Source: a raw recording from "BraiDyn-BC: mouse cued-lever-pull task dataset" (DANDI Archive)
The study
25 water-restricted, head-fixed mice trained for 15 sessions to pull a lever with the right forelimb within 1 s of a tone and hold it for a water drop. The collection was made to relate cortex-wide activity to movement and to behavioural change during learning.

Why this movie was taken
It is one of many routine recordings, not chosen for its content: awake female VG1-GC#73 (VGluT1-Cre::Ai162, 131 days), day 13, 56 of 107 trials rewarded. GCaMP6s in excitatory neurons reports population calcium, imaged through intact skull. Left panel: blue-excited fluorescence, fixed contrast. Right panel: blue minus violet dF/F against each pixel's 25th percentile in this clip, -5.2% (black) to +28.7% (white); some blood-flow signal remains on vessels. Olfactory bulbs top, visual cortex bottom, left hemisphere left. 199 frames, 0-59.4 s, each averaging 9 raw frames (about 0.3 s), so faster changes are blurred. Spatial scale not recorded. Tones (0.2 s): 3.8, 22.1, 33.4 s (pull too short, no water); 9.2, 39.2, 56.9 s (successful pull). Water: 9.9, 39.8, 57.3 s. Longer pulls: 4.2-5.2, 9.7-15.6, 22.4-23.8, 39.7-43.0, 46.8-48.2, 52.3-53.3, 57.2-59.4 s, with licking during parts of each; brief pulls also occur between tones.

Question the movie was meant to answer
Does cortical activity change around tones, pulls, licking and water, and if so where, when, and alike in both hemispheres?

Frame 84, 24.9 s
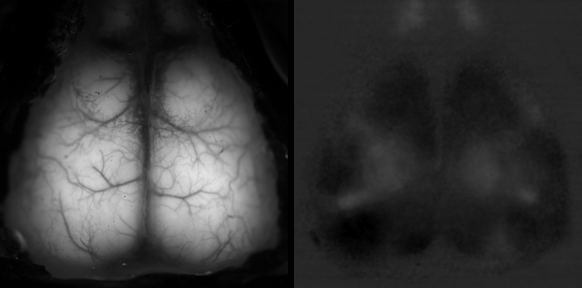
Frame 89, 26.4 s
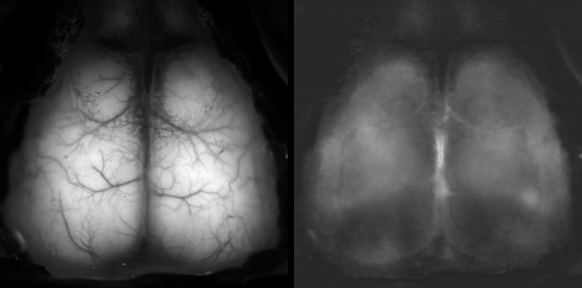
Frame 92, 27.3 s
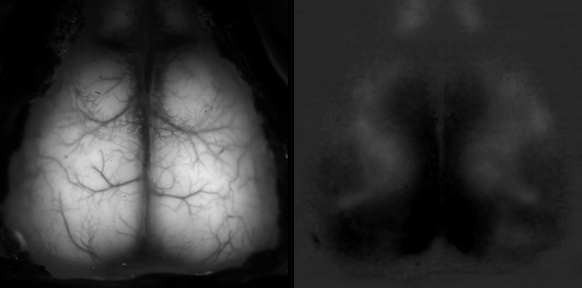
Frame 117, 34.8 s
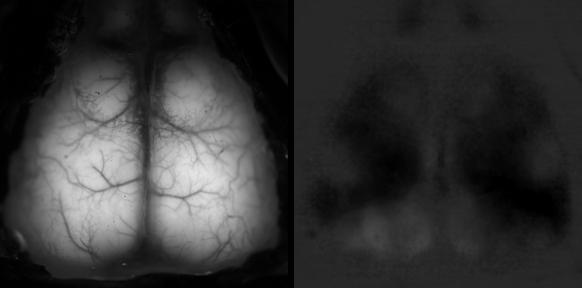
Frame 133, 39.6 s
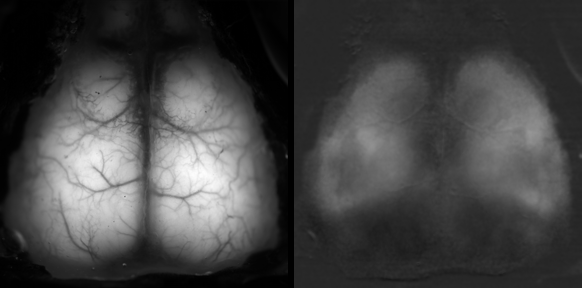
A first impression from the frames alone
The strongest visual event has no scored trigger and is strongly right-biased. Seen: at 32.1 s right lateral visual cortex saturates the display (above +28.7%), with a smaller left focus and raised medial visual cortex. It precedes the tone at 33.4 s, with little body movement (Note 12). Vessel edges show slight brain displacement, but a broad bilateral focal rise does not look like an edge effect. Weaker right-biased events at 1.2, 3.3 and 28.8 s make a repeating asymmetry likely. Inference: an eye movement or an unrecorded visual stimulus, a spontaneous visual event, or an abnormal synchronous discharge, since some GCaMP6 transgenic lines are known to show aberrant cortical events.

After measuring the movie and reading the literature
Brief lopsided visual cortex flare, no logged trigger
Once in a minute of recording, one mouse's right visual cortex briefly lit up about twice as strongly as its left with no logged cue at that moment; the flare looks like real calcium activity, and other mice show related but mostly more widespread and more symmetric flares, but nothing here shows what caused it.

The cause could not be tested: that needs the eye video, unaveraged frames, the true violet channel and field potentials, none available here. What follows separates what was seen from what is guessed.

Seen: at 32.1 s, with no logged tone, lick or pull at that moment, right lateral visual cortex brightens abruptly, with a smaller mirror focus on the left and a weak medial rise. The display clips the right focus; the blue signal recovered from the left panel is 31.4% in the right region and about 12% in its left mirror. The event builds from frame 105, jumps within one frame, is about 0.6 s wide and is gone by frame 112. Weaker episodes at 1.2, 3.3 and 28.8 s share its map (r 0.79-0.90), but at other times the left leads, so this is not fixed sensitivity.

Could processing have made it? Averaging nine frames blurs the width and could hide a faster event, but cannot create a focal rise. The 60-s excerpt sets the baseline and makes 'rare' a statement about this clip only. Subtraction is not the source, because raw blue shows it; the implied violet falls in the same place and dark corners stay dark. Frame 108 carries the clip's largest image shift, 0.30 px, but undoing it changes the event by about 1 point. The shift itself seems to be a registration error driven by activity: predicted and observed shifts correlate at 0.87-0.96 in 6 of 6 movies, and a pure-shift control shows the test is not circular. The displaced vessel edges are therefore no evidence of a head jerk.

Is it special? In three other mice I counted 18 brief visual events, 9 of them strong. Only 2 of those 9 are clearly lopsided, and none of the 18 is both as one-sided (0.48) and as confined to visual cortex (anterior/visual 0.05) as this one; the closest is one event in mouse #63 (0.40; 0.23). Two other sessions of this mouse have none comparable. The broad kind is common; this form was seen once.

Inferred: an eye movement or spontaneous activity, about 73% together. V1 responds to saccades without retinal input and monocular V1 is the less bilateral part of visual cortex. Against: saccades should recur within a minute, and only one event is this large. Aberrant discharge (about 14%) fits poorly, since published events are frequent, antero-lateral and symmetric and the authors report none. Light at the eye (about 10%) is untested. The observation is confirmed; its cause cannot be told.

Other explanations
1. Motion artefact: rejected, <2%. Frame 108 has the clip's largest structural shift (0.30 px, also on skull debris), which looked like a head jerk. The shift is mostly a registration error caused by activity: a motionless synthetic frame carrying only the activity pattern makes intensity registration report -0.18 px on that axis. Circularity check: a pure 0.3 px shift put through the same steps predicts only 0.04 px of the opposite sign, and with the observed shift undone first, predicted and observed vertical shifts still correlate at 0.87-0.96 in 6 of 6 movies; frame 108 then has no residual shift of note (-0.012 px, rank 105 of 199). The authors used rigid registration of blue frames and applied it to both channels. Their raw shift vectors were not available. Real motion that was correctly removed is not excluded.
2. Blood flow: <2%. Implied violet moves opposite to blue in the same frame.
3. Light reaching the eye: about 10%. For: visual restriction. Against: darkness, light shield, filled head-plate gaps. Untested.
4. Aberrant synchronous discharge: about 14%. For: abrupt, >10% dF/F, and the unusual focal form. Against: published events recur at 0.1-0.5 Hz, favour antero-lateral cortex, are weaker or rarer in visual cortex and nearly always symmetric; here one event in 60 s with a build-up from frame 105; the authors report none. Averaging hides the true width.
5. Expecting the tone 1.3 s later: about 1%; absent before the other 5 tones.

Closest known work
Nearest: PMC6510533 (passages read): ongoing widefield activity is largely bilateral, with monocular V1 less bilateral. Same: ongoing, partly asymmetric V1 activity. Differs: correlations, not single large events. Left as new: one large, focal, right-dominant example in darkness.
PMC9534749 (passages read): V1 responds to saccades in head-fixed mice, including after retinal TTX; about 3.1 saccades/min. Differs: electrodes in one hemisphere, no widefield amplitude.
PMC10506534 (passages read): saccade-responsive neurons across visual areas, including on grey screen. Differs: two-photon, small percentages of cells.
PMC8747496 (passages read): saccades accompany attempted head rotations in head-fixed mice. Considered while the shift looked real.
PMC5604087 (passages read): aberrant GCaMP6 events; more frequent, larger spread, antero-lateral, symmetric.
PMC5550430 (passages read): drug-induced V1 interictal events at retinotopically matched sites; induced, and far larger than visual responses.

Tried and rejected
Head-jerk reading: events co-occurred with the largest shifts (circular-shift p 0.005 in main and #63, 0.015 in #61, but 0.11 in #130); rejected by checks. An earlier pooled p of 0.0 is limited by 5,000 draws and is not used. Whole-image phase correlation found no shift; it is blind here because the frames were already aligned by intensity. The gradient method read an injected 0.30 px as 0.35 px and a signal-only frame as 0.01 px. The call-36 test could have been circular, so a check repeated it with the shift undone and with a pure-shift control. Fixed left/right sensitivity: rejected by symmetric and left-biased frames. Implied violet inside clipped pixels at frame 108 is invalid and unused. 'Ordinary in all respects' was dropped after a check (0 of 18 match). ROIs and event thresholds were set by eye. A check failed and was rerun as a check. Checks found nothing closer.

